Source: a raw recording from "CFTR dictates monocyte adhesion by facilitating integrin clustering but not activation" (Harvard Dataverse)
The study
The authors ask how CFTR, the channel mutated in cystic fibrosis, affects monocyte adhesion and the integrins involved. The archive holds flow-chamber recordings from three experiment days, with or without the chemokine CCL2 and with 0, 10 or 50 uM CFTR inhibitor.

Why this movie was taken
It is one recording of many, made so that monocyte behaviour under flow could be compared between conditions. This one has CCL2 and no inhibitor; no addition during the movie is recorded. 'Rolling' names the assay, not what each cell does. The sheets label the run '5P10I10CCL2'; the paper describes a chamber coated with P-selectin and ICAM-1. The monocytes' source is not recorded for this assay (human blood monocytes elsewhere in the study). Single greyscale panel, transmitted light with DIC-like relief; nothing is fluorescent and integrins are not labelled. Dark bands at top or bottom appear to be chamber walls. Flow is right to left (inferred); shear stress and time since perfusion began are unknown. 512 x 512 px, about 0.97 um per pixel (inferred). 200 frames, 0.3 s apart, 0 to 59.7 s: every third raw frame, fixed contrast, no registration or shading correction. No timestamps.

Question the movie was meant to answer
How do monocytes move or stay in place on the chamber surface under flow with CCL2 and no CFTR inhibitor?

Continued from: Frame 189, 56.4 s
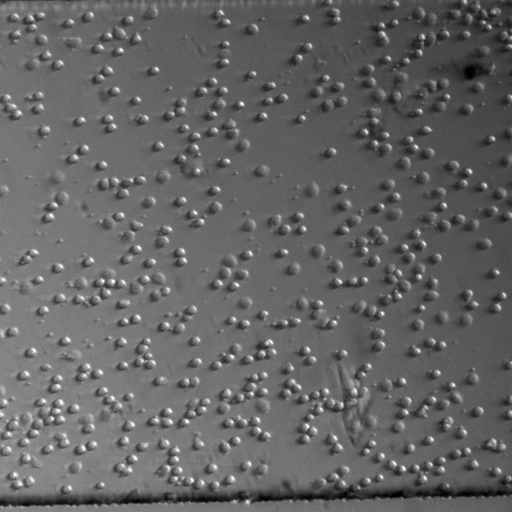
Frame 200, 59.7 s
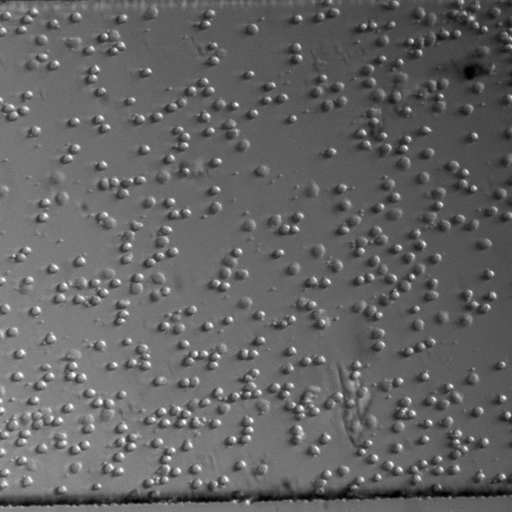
Monocyte adhesion ends the minute as it began: most compact cells roll or stick and slip, while a minority stays arrested. The row of four, the cell above and the cell tucked beneath have held for the whole minute, still round, and an isolated compact cell in the open area also stays put. Lone rollers cover about 3-16 µm in 3.3 s. Such lasting hold probably reflects ICAM-1-bound integrins, though nonspecific sticking is not excluded.

Clumps still fail piecemeal. In the dense lower field, a row's leading cells blur around 57.6 s, slip roughly 25 µm and join slower cells by 58.2 s; about three partners lag behind as a column. Probably the lagging cells kept more selectin bonds. Beyond the elongated object, the curved chain repacks into a rosette by 58.2 s, then its members begin to slip at 59.7 s.

Over this minute, CCL2-exposed monocytes show stable but selective arrest without obvious spreading. About a quarter of the cells present at the start never leave their places. CFTR's contribution can only be judged against inhibitor-treated runs.

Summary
Monocytes on this P-selectin/ICAM-1 floor use two kinds of hold. In other work, PSGL-1/P-selectin bonds turn over to allow rolling, and CCL2 through CCR2 triggers β2 integrins to grip ICAM-1 (PMC13685610). Neither bond is visible here.

From 0 to 59.7 s, about two thirds of compact cells are on the move in any 3 s, mostly at 1-4 µm/s, with sudden slips. About a quarter of all the cells present at 0.0 s (134 of 514 detected) keep their places for the whole minute. They include a row of four round cells, the one above and the one tucked beneath, while cells near them move on. Most pale, broader cells also stay fixed.

Crowded cells lodge, let go and repack. One group runs into the elongated object at 38.7-41.7 s, stalls until about 44 s, then leaks away; a later block has only partly crossed it by 53.1 s. Some cells are carried about 100 µm almost freely (32.1-32.4 and 54.3-55.2 s). Slower neighbours often act as brakes. New cells keep arriving, but lasting arrest grows little if at all: the newly steady places inspected late on already held a cell at 0.0 s.

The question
This movie shows clearly how the monocytes move: most roll slowly or stick and slip, some jump tens of micrometres, and a minority holds without obvious spreading. The row that holds for all 59.7 s, while rollers pass nearby, is the best evidence of arrest. The 41.1-53.1 s sequence shows that stopping can instead be temporary obstruction.

It does not show why cells hold. Integrin-mediated grip is the likely explanation, but durable selectin bonds or nonspecific sticking remain possible. Single fields from the same day give context: whole-minute holders are about 80% in a second CCL2 field, 3-6% in two fields without CCL2, and 7% with CCL2 and 50 µM CFTR inhibitor. That fits CCL2 promoting arrest and the inhibitor opposing it. In related work, CFTR-deficient monocytes cluster integrins poorly while activating them normally (PMC13685610). Still, the two CCL2 fields differ threefold, shear is unknown, and single fields are not replicates.

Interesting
First, lasting arrest is denser in the upstream half: 36% of cells there hold all minute, against 17% downstream. Uneven ligand or longer residence near the inlet could cause this. I am confident of the pattern but not its cause. Reversing the flow, imaging several positions and staining the coating would separate these.

Second, sudden slips are not confined to clumps: an isolated cell moved about 26 µm in 0.3 s (0.9-1.2 s), then crept again. In neutrophils on P-selectin, breaking one load-bearing tether makes the cell jump (PMC4928115), so a similar failure is plausible here. Whether clumps slip more often is unsettled, because crowding hampers tracking. Full-frame-rate tracking across cell densities and shear stresses, with PSGL-1 blockade, would test it; counting only isolated cells would show how far crowding biases adhesion scores.

Third, some round cells carry small satellites a few micrometres across (for example at 44.1 and 59.7 s). They could be platelets, which might add P-selectin, or blebs of stressed cells. I am unsure. CD41 and annexin V staining, then comparing rolling of cells with and without satellites, would tell.

